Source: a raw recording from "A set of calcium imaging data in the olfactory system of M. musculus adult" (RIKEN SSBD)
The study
The authors use in vivo two-photon GCaMP imaging at several stages of the mouse olfactory system (sensory neuron cell bodies, their axon terminals in glomeruli, and mitral/tufted cells) to compare activity during nasal airflow and during odors.

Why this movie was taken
It is one of a series of short scans of the dorsal olfactory bulb in a living, anesthetized adult mouse, made without a listed odor. Mitral/tufted cell dendrites in glomeruli carry GCaMP3 (brighter when calcium rises). Both panels show the same 509 x 64 µm strip, 0.66 µm per pixel, enlarged 3x. Top, gray: lightly smoothed fluorescence at fixed contrast. Bottom: dF/F against the mean of the whole movie, 5 µm blur; black no change, red +12%, yellow +32%, white +60% or more, blue -10%, cyan -20%. 120 frames, 0.069 s apart, 0.0 to 8.2 s. Sniff times and airflow condition are not given. Because the baseline is the movie mean, colors show deviations from average, not from rest. There is no motion or bleaching correction, so tissue shifts or drift can also produce color. The recording was not selected for its content and may be uneventful.

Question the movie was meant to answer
Does mitral/tufted dendrite fluorescence change over time without a listed odor, and if so, where and with what timing?

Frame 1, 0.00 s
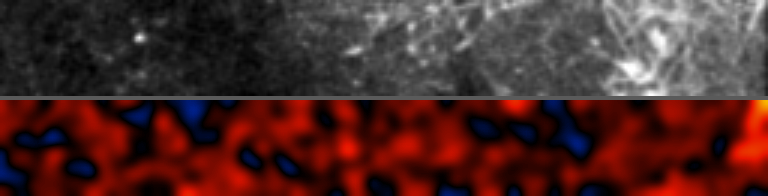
Mitral and tufted cells are the bulb's output neurons, and here their GCaMP3 reports calcium in dendrites near the dorsal surface. In the mouse, each typically sends one apical dendrite into a single glomerulus, where its tuft receives glutamate from sensory axons expressing one odorant receptor, while periglomerular and short-axon cells adjust that drive. Depolarization and spikes open calcium channels, so the tuft brightens. In anesthetized mice, breathing at 2-4 Hz paces these cells even without odor, probably in part because sensory neurons respond to airflow itself [PMC7378796]; this scan asks whether such activity appears here. Purified GCaMP3 releases calcium with a half-time near 0.13 s at body temperature [PMC4630588], so it will round off bursts but can still ripple at that rate.

Labelled processes are densest toward one end of the strip, where thick, bright dendrites interlace, probably in or beside a glomerulus; finer neuropil lies in the middle, and the far end is dim with one bright spot. That resting brightness reflects expression and depth as well as calcium. Most of the strip sits modestly above its movie average, in grainy patches, with the largest excess at the border beyond the dense dendrites. This could be the tail of a response, but early bleaching, noise or edge motion would look similar, so one frame cannot establish activity.

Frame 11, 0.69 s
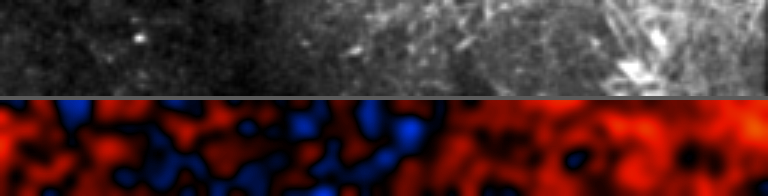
The dendrites in and around the dense end rise together a second time, which begins to look like repeated shared drive. They dip to about their average at 0.14 s, climb to 6-10% above it by 0.28 s, sink back to roughly 1-2% by 0.48 s, then climb over three scans to about 10% at 0.69 s. The rounded neuropil beside them follows the same course a little more weakly. The middle dendrites do not: they drift down from 7-8% above average to zero, so the second rise is confined to one side of the strip.

Common sensory input to the tufts of one or a few neighbouring glomeruli, perhaps at each inhalation, would produce simultaneous rises like these, about 0.4 s apart, which is a normal sniff interval for an anesthetized mouse [PMC7378796]. No sniff record tests that, and breathing also moves tissue in and out of focus. The falls are not too fast for calcium: GCaMP3 can lose half its calcium in about 0.13 s, and these dips may not reach rest. Two cycles are too few to call a rhythm.

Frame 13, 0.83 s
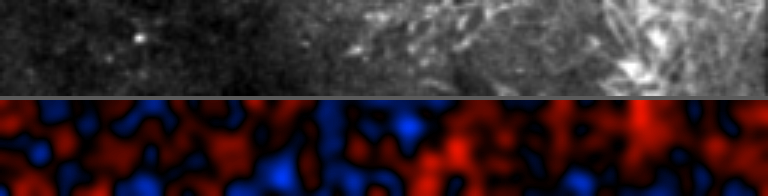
The dendrites at the dense end come down from their second shared rise about as quickly as they went up. From roughly 10% above average at 0.69 s they fall to about 7% at 0.76 s and 3-4% at 0.83 s, and the rounded neuropil falls with them, from about 8 to 2%. A narrow band over the thick dendrites keeps about 10%.

That speed does not rule calcium out. At body temperature GCaMP3 should lose about half of its bound calcium in two scans [PMC4630588], and because zero here is the movie average, we do not know how far above rest the dendrites still are. If an inhalation drove the rise, a fall within 0.15-0.2 s would be tuft calcium clearing once the sensory axons fall quiet. A brief focus shift from breathing could have the same timing, so the cause stays open; whether the dendrites rise again about 0.35-0.4 s after this peak is the useful test.

One small site among the middle processes stays about 10% below average throughout. It could reflect lower calcium there than later, or a dendrite lying slightly out of focus, but the scan noise of so small a patch is about half that deficit.

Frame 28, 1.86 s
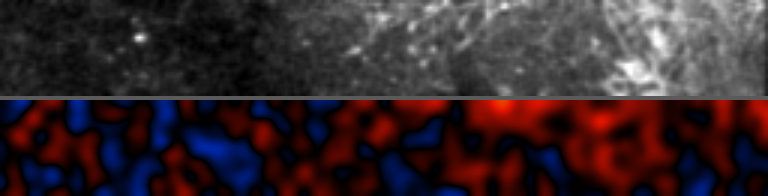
The mitral/tufted dendrites at the dense end are pulsing. After the peak at 0.69 s they rise again together at about 1.03, 1.38 and 1.79 s, so with the one at 0.28 s there are five rises, 0.34-0.41 s apart. The later ones are smaller, about 5% above average at 1.03 and 1.38 s. The thick dendrites and rounded neuropil reach 7-8% at 1.79 s and are already falling at 1.86 s; in the sharpest trough, at 1.65 s, the dense end and the middle are 2-4% below average.

A rhythm near 2.7 Hz is what breathing should impose: each inhalation draws air over the epithelium, sensory axons release glutamate into the tufts, and tuft calcium rises and then clears before the next breath. In anesthetized mice each inhalation gives the mitral/tufted population its own fluorescence rise [PMC3610170]. Breathing also moves the bulb, so the rhythm alone does not prove calcium, but it is not random noise.

The middle dendrites do not clearly share it. A small patch at the strip's edge stays elevated at 1.17, 1.38 and 1.52 s, long enough for a local transient, though a dendrite could simply move into view there. The low middle site I called steady lost its deficit by 1.17 s.

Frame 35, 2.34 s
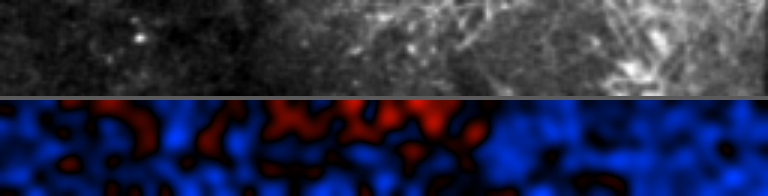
The dendrites at the dense end keep their rhythm. The rise of 1.79 s is gone by 1.93 s, a new, weaker one reaches about 3-4% above average in the thick dendrites and rounded neuropil at 2.14 s, and all of them are 5-7% below average by 2.34 s. The intervals still fit one rise per breath, followed by calcium clearance. The fine process beside the neuropil looks clearer at 1.93 s than at 1.86 s, but its outline varies this much from scan to scan through noise alone, so it does not show that focus made the earlier rise.

The level beneath the rises is sinking as well. Weaker drive on each breath, adaptation of the sensory neurons or bleaching would all do this.

The middle dendrites behave differently: they average 3-5% above their mean from 2.07 to 2.28 s, with patches of 10-15% near the strip's edge, and have mostly lost it by 2.34 s. A rise held over four scans is long enough for a calcium transient. Separate timing would mean that these tufts belong to another glomerulus with its own receptor and drive, but a single slow rise could also come from tissue movement.

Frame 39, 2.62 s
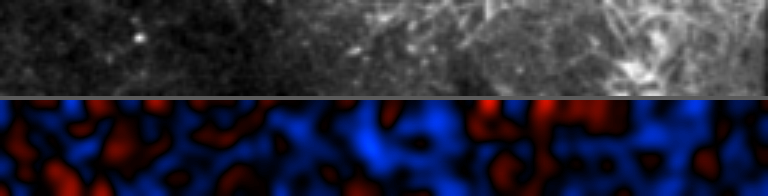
The dendrites at the dense end pulse again, but now from a lower level. They reach their lowest point so far at 2.41 s, 6-8% below average, then recover to within about 0-3% of it by 2.55 s, roughly 0.4 s after the previous peak. The rounded neuropil recovers with them and ends slightly above average from 2.55 to 2.62 s. Its small excess wanders, first beside the dark gap, then deeper inside, then along the strip's edge, yet a single small patch carries about 4% scan noise, so the averaged tuft says more than the patches. On that average, the timing fits another breath-driven rise in a glomerular tuft.

The middle mitral/tufted dendrites have lost their excess: they fall from slightly above average at 2.34 s to about 5% below by 2.62 s. That decline takes four scans, slow enough for calcium to clear once drive stops. They go on falling while the dense end recovers, so the two regions are not simply brightening and dimming together, as a laser or whole-field fluctuation would make them. Tilt of the tissue could still separate them.

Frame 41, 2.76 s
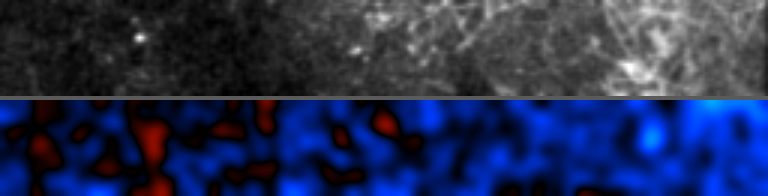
The mitral/tufted dendrites are between pulses. Within two scans the dense end drops from about 3% below average to 7% below over the thick dendrites and 11% below toward the outer border, and the rounded neuropil goes from slightly above average to 7% below with it. This is the same fall that has followed every earlier rise, at the expected time. If breathing sets the pulses, sensory axons are quiet in this phase, tuft calcium is being pumped out, and feedback inhibition from periglomerular cells could deepen the fall; no inhibition is measured here.

The trough is the deepest yet because the level beneath the pulses has also been sinking for about 2 s. Since zero is the movie mean, dendrites here may simply be nearer rest. Bleaching may add to the sinking, but not to a fall this sudden. The dark gap and main dendrites keep their shape, so there is no obvious slip, though a small focus change with each breath could contribute.

The middle dendrites also stay low, at about 6% below average, while the dim end remains mixed, as expected where noise dominates weak fluorescence.

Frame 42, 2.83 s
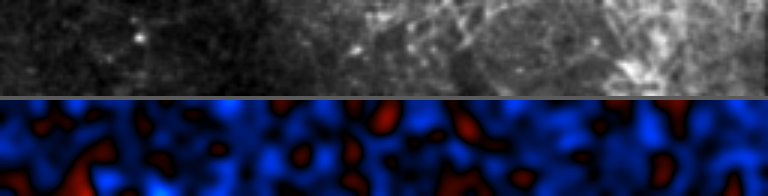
The mitral/tufted dendrites are turning upward again. In one scan the dense end rises from 11 to 5% below average toward the outer border and from 7 to 3% below over the thick dendrites, and the rounded neuropil gains about 2%. They are still below the movie average, so the map looks like a fading deficit, but a shared rise of about 5% is much larger than the 1% scan noise of a region this size.

It comes at the point in the cycle where earlier upswings began, about 0.3 s after the peak at 2.55 s. GCaMP3 can brighten within a scan, so calcium entering the tufts as the next breath drives the sensory axons would look like this. The small patches beside the thick dendrites that cross above average are not separate events; they are where noise adds to the common rise.

The base of the thick dendrites changes outline slightly between the scans, so some movement may accompany the pulse. The middle dendrites recover too, from about 6 to 3% below average, which is not yet enough to say that they share the drive.

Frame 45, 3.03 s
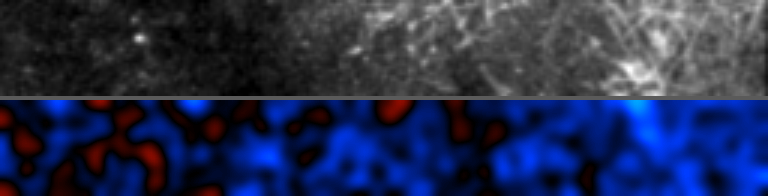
The mitral/tufted dendrites complete another pulse and fall back. The rounded neuropil comes up to its average at 2.89 s, with the dense end 1-2% below, about 0.35 s after the previous peak; by 3.03 s the dense end is about 8% below average and the neuropil about 5%. The deficit then looks uniform because most of the tufts are in the same, quiet phase of the cycle. A drop of 5-7% in one scan is fast, but GCaMP3 can shed about 30% of its bound calcium in that time, and any calcium signal is riding on an unknown level above rest.

No sharpening or blurring of the neuropil's fine processes here exceeds scan noise, so a focus change is possible but not shown.

A narrow deficit among the thick dendrites persists from 2.83 s through every scan and reaches about 15-20% below average near the strip's border. Its neighbours share the cycle but not this depth. Lower calcium in one dendrite could do this, but so could that dendrite sitting slightly off its average position.

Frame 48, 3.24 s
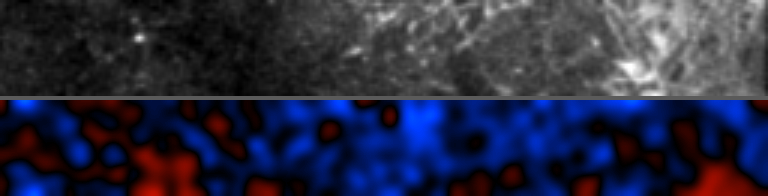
The mitral/tufted dendrites at the dense end begin another rise after a longer quiet phase. They stay 5-8% below average from 3.03 to 3.17 s, then climb in one scan to about 3% below over the thick dendrites and 1% below toward the outer border at 3.24 s. The rounded neuropil starts up too, more weakly, while the middle dendrites remain about 7% below average. A longer gap before this rise would fit one slow breath, or a breath that drove these tufts poorly.

One small site beyond the thick dendrites leads: it sits slightly above average at 3.10 and 3.17 s and widens to roughly 10% above by 3.24 s. Calcium entering one dendrite or part of a tuft ahead of its neighbours could do this, although its early excess is no larger than the noise of a small patch. The narrow deficit among the thick dendrites now survives mainly at the strip's border, because the shared rise has lifted the rest.

Movement with the breath could still contribute to a change this quick, so the rise is better evidence for a shared rhythm than for any one dendrite.

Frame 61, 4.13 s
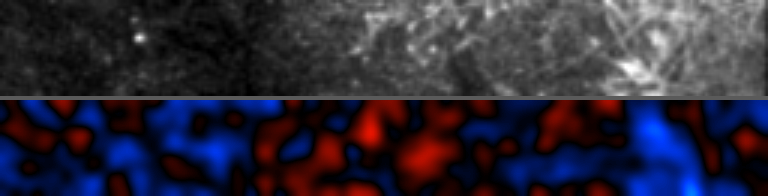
The mitral/tufted dendrites resume pulsing at a higher level. The dense end peaks at 3.38 and 3.65 s, reaching about 5-8% above average at the second, and less clearly around 4.00-4.07 s, and dips slightly below average between the last two. The rounded neuropil stays raised through both of the first peaks and falls to its average only at 3.79 s. That plateau is what GCaMP3 would show if breaths came close enough for calcium not to clear between them; it could also be two overlapping inputs.

The dim end jumps to about 10% at 3.38 s, where little labelled dendrite is visible. Out-of-focus dendrites could supply that, and so could whole-tissue movement, so this rise is less specific than the others.

The site beyond the thick dendrites stays elevated, about 10-15% at 3.72 s, then fades to a remnant at 3.86 s, a course compatible with a local transient on top of the shared pulse.

Middle dendrites stay about 4% low until 3.58 s and then reach 7% above average at 4.07 s, on their own schedule. By 4.13 s the dense end is falling into its next trough while they are still up.

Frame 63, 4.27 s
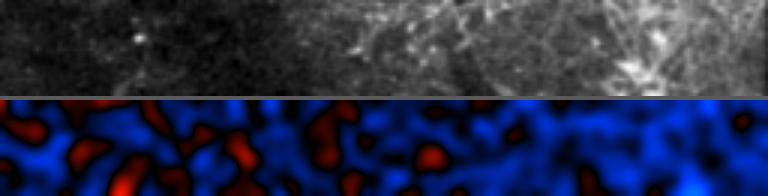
The mitral/tufted dendrites are in the trough after the weak rise near 4.00 s. Between 4.13 and 4.27 s the thick dendrites sink to 6-8% below average, the outer dendrites to 7% and the rounded neuropil from its average to 6%, so the tufts on this side of the strip fall together as they have after each pulse. If breathing sets the pulse, sensory input is weak at this moment and calcium is returning toward rest.

The bright dendritic spot beside the thick dendrites is the deepest point, about 17% below average at 4.20 s and recovering by 4.27 s. It dims without becoming wider, and the thick base next to it stays bright and distinct, so simple blurring does not describe it. Calcium falling in that process, or a small structure leaving the plane, are both possible; recovery in one scan makes movement of that structure rather more likely.

The middle dendrites go from about 4% above average to 3% below in the same two scans, a little later than the dense end. In the dim end, a patch brightens where a faint process comes into view, which could be movement or calcium in that process.

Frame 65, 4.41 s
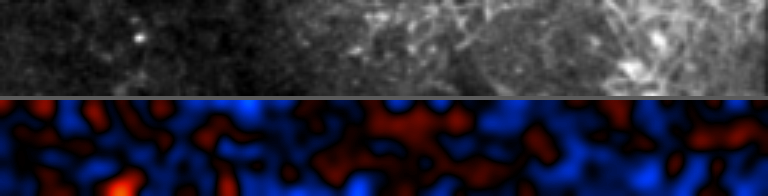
The mitral/tufted dendrites at the dense end begin their next rise from this trough. In two scans the outer dendrites go from 7 to 1% below average, the thick dendrites from 6 to 3% below and the rounded neuropil from 6 to 3% below. The map looks patchy because the rise ends close to zero, where scan noise decides the sign of each small patch, but the regions change together. That is the shared upswing expected if the next breath is now driving the tufts.

The middle dendrites gain about 3% as well, first on the side toward the dim end at 4.34 s, then reaching the dark gap by 4.41 s. This could be their own calcium rise, but is small.

In the dim end, the excess along the faint process keeps its place and stays strong, near 25% at 4.27 s and almost 40% at 4.34 and 4.41 s when averaged over a small patch, far above the 10% scan noise there. Calcium in one dendrite is possible, and it is not tied to the pulse of the dense end, though a lasting shift of a thin process into the plane would look similar.

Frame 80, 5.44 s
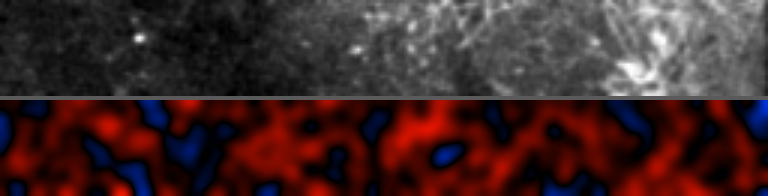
The mitral/tufted dendrites show two separate behaviours here. At the dense end the pulse goes on, smaller and less regular than before: it peaks near 4.48, 4.75 and 5.17 s, only a few percent above its troughs, and is rising again at 5.44 s. Weaker or shallower breaths, or adapted sensory neurons, would reduce it in this way.

The middle dendrites do not follow. They sit about 5% below average until 5.24 s, then jump to 6% above at 5.30 s, across their whole width, and hold there. The dim end joins them. The dense end is still in a trough at 5.37 s and reaches 3-4% above average only at 5.44 s, so the strip fills from the middle outward rather than all at once. An input to the middle tufts could raise GCaMP3 within one scan, and the excess lasting for three scans favours calcium; the tissue did not move sideways measurably then, but depth is unknown.

The bright dendritic spot rises about 10% at 4.69-4.75 s and fades by 4.96 s. The faint process in the dim end keeps most of its excess until about 4.89 s and loses it by 4.96 s, a course of more than half a second that fits a local transient or slow drift through focus.

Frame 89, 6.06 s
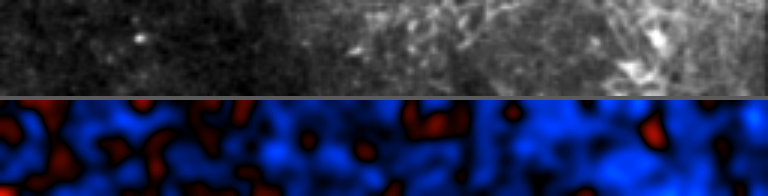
The mitral/tufted dendrites at the dense end pulse twice more, near 5.51 and 5.86 s. The first lifts the thick and outer dendrites to 3-4% above average and is over by 5.65 s. The second is strongest in the outer dendrites, which are 3-5% up from 5.79 to 5.93 s, with patches of 10-15%, while the thick dendrites gain only 1% and the neuropil stays near its average. The same breath can drive neighbouring glomeruli unequally, since each receives axons from a different receptor type, so unequal pulses are not surprising.

The middle dendrites keep their 4-6% excess from 5.30 to 5.65 s and fade to average at 5.72 s. A rapid rise, half a dozen scans held high and a decline over two scans is a plausible calcium transient, and its timing is independent of the dense end.

By 6.06 s all regions have fallen, the dense end and rounded neuropil to 6-7% below average, as after earlier pulses. The bright dendritic spot beside the thick dendrites stays 5% up, so its calcium or its position in the plane is changing separately from its neighbours.

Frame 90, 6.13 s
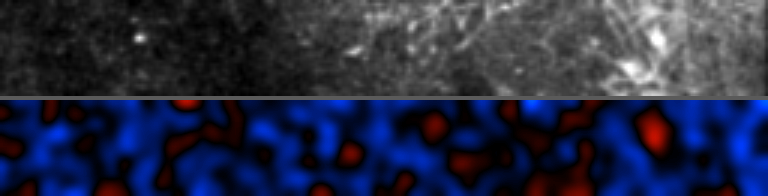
The mitral/tufted tuft in the rounded neuropil starts upward. In one scan it goes from 7% below average to 1% below, and the thick dendrites from 7 to 3% below, while the outer dendrites and the middle stay low. The neuropil then looks like a mixture because it has arrived near zero, where scan noise sets the sign of each patch; a gain of more than 6% over a whole compartment is far more than noise. It comes 0.2-0.3 s after the peak at 5.86 s, when the next pulse was due, so another breath driving this glomerulus is the simplest neural reading.

The neuropil leading the outer dendrites is new. The scan reads the strip line by line within each frame, which can shift apparent timing by a fraction of a scan, so I would not make much of the order.

The bright dendritic spot beside the thick dendrites holds its excess and widens it, reaching roughly 15% at its peak. The thick dendrites are no sharper than at 6.06 s, so better focus does not obviously explain this; calcium entering that dendrite alone remains possible.

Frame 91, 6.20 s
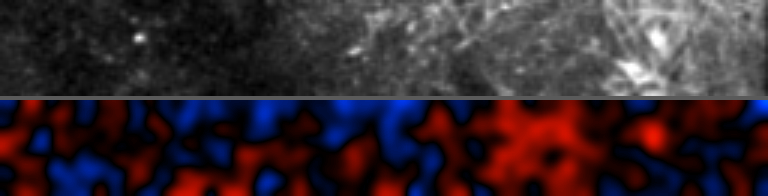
The mitral/tufted tuft in the rounded neuropil is in a clear upswing, the most glomerulus-like change so far. Within one scan it goes from 1% below average to 8% above it, with patches of 10-15% almost continuous between the dark gap and the thick dendrites. The outer dendrites rise by a similar step, from 6% below to 1% above, and the thick dendrites by 4%, so the neuropil is leading or strongest in a rise that all of them share. Shared sensory input to one glomerulus should fill one compartment and largely stop at its borders, as this does on the side of the middle dendrites, and the upswing that began at 6.13 s falls on the beat of earlier pulses.

The fine process beside the gap softens in this scan, but its outline varies as much by noise at other times and shows no consistent relation to brightness. A focus change with each breath remains possible. Recurrence in the same compartment at the next breath, rather than slow decay, is the better test, because GCaMP3 can halve in about two scans.

The bright dendritic spot stays about 10% up.

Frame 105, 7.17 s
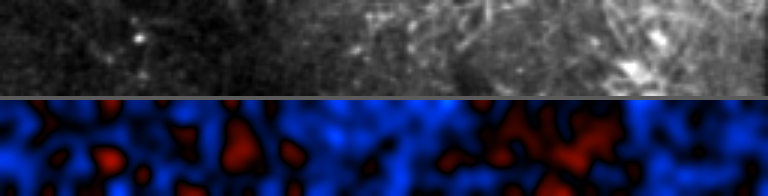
The mitral/tufted tuft in the rounded neuropil repeats its rise, which supports the glomerulus reading of 6.20 s. It peaks at 8% above average at 6.27 s, falls to about average by 6.34-6.41 s, and peaks again at 10% at 6.61 s, one breath-like interval later. The thick and outer dendrites peak with it both times, and again at 6.96 s, when the neuropil hardly takes part. Calcium clearing by half in about 0.13 s would allow these dips, so repeated inhalations driving one tuft is the leading reading; a third breath that moves the dense dendrites but not this tuft could mean its drive has weakened.

The middle dendrites again keep their own time. They are 6% up at 6.27-6.34 s and stay 2-3% up until 6.75 s, then sink steadily to 8% below average by 7.17 s. Less sensory drive, local inhibition or a slow focus drift could produce such a decline.

By 7.17 s the dense end is in another trough and the neuropil sits near its average. The bright dendritic spot dips at 6.34 s, is about 5% up for much of 6.55-7.03 s and then drops, so it partly follows the pulse of its neighbours.

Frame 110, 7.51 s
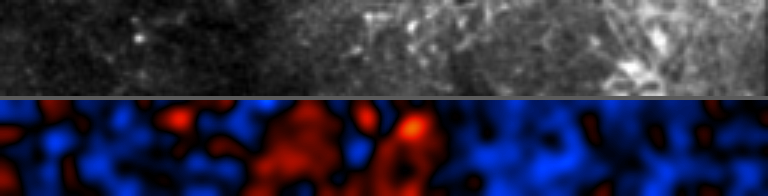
The middle mitral/tufted dendrites swing out of their low phase into a rise that builds over four scans. They average 8% below their mean at 7.24 s, 5% below at 7.30 s, cross it at 7.37 s and reach 4-5% above at 7.44 and 7.51 s. The rise appears first toward the dim end and at a small site before the dark gap, and the two then join. A smooth climb across the region fits a common input to the tufts there.

The site near the gap grows in place, about 6, 17 and 25% above average at 7.37, 7.44 and 7.51 s, five times the scan noise of such a patch. It lies over a bright dendritic spot, so calcium entering one dendrite or part of a tuft is a good candidate. The neighbouring processes do not change sharpness measurably, which leaves focus less support.

The dense end pulses only weakly, its outer dendrites reaching 1% above average at 7.44 s and falling to 3% below at 7.51 s. The rounded neuropil takes no part and sinks to 8% below average. The two sides of the strip are therefore driven differently here, or the tissue is tilting.

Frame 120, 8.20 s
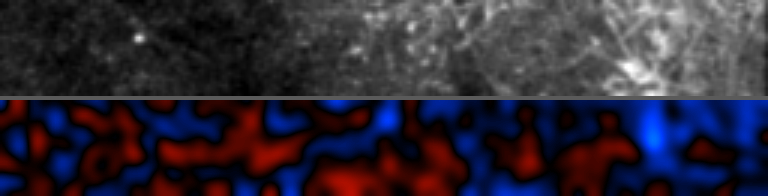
The mitral/tufted dendrites end the recording still pulsing. The dense end peaks at 7.72 and 8.06 s and at 8.20 s is 3-4% below average, in another trough. Across the scan it has peaked 22 times, on average every 0.37 s, or 2.7 Hz, close to the 0.41 s sniff interval of other anesthetized mice [PMC7378796]. The swing is about 6% in the outer dendrites, 4-5% over the thick dendrites and 4% in the rounded neuropil, with no clear rhythm in the middle.

Calcium driven by each breath is the best reading. Sideways tissue motion also follows the rhythm but is under 0.1 µm, too little to make these changes. The thick dendrites vary slightly in sharpness with it, so some focus movement is likely; the outer dendrites, which pulse most, do not. Without sniff times or a calcium-insensitive marker, movement in depth is not excluded.

The middle site falls from 25 to about 10% by 7.65 s, as GCaMP3 should, then peaks again near 22% at 7.86 s, one breath interval later, and is lost by 7.99 s. Two inputs to one dendrite are plausible. The bright dendritic spot dims about 13% at 8.20 s without widening, so calcium or position could explain it.

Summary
Mitral and tufted cells carry the bulb's output. Typically, each sends an apical dendrite into one glomerulus, where sensory axons excite its tuft and local interneurons adjust that drive; depolarization admits calcium, which GCaMP3 reports. In anesthetized mice, breathing paces this pathway even without odor [PMC7378796]. Here the dendrites at the dense end pulsed throughout, 22 times in 8.2 s, every 0.37 s on average (2.7 Hz). The rounded neuropil beside them pulsed in step but less reliably, most strongly at 6.27 and 6.61 s. Pulses were large early (0.28, 0.69 s), rode on a sinking level to about 3.2 s, recovered near 3.65 s, and were weakest around 4.5-5.2 s. The middle dendrites had no clear rhythm; they rose on their own schedule at 2.07-2.28, 4.00-4.13, 5.30-5.65, 6.27-6.75 and 7.37-7.51 s. Fluorescence fell by about 4% at the dense end over the movie, from bleaching, less activity or both. GCaMP3 can halve in about 0.13 s at body temperature [PMC4630588], so the quick falls do not exclude calcium.

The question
Yes, fluorescence changes without a listed odor, with a regular rhythm at one end of the strip. The swing is about 6% in the outer dense dendrites, 4-5% over the thick dendrites and 4% in the rounded neuropil, at a frequency typical of anesthetized breathing. Other scans in this series pulse at 2.75-2.8 Hz; in one, taken at a different frame rate, a single sharply bounded, glomerulus-sized compartment pulses most strongly. That argues against noise, laser drift or sampling artefact and favours breath-paced activity in particular glomeruli. Sideways tissue motion shares the rhythm but is far too small to cause it. Movement in depth is not excluded, since the thick dendrites also change sharpness slightly at this rate. Sniff times are missing, so the link to inhalation, and airflow as its cause, remain inferences.

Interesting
1. The pulse differs by region: strongest in the outer dense dendrites, weaker in the neuropil, unclear in the middle. Neighbouring glomeruli may receive different drive from the same breath. Moderate confidence in the regional difference, moderate-to-low that calcium causes it. Test: align motion-corrected traces and a calcium-insensitive fluorophore to sniffs, with nasal airflow switched on and off.

2. The middle dendrites jumped from 5% below to 6% above average in one scan at 5.30 s, before the dense end rose, and held for about 0.35 s. This could be a calcium event in a separate glomerulus. Low-to-moderate confidence, because depth movement was not measured. Test: volumetric imaging, with glomerular borders mapped by odors.

3. A faint process in the dim end stayed roughly 20-40% up from about 4.3 to 4.9 s, and a middle site rose twice, at 7.51 and 7.86 s, one breath interval apart. These could be calcium transients in single dendrites. Low confidence, since thin processes can drift through focus. Test: repeated trials with fast imaging that follows each process through depth.

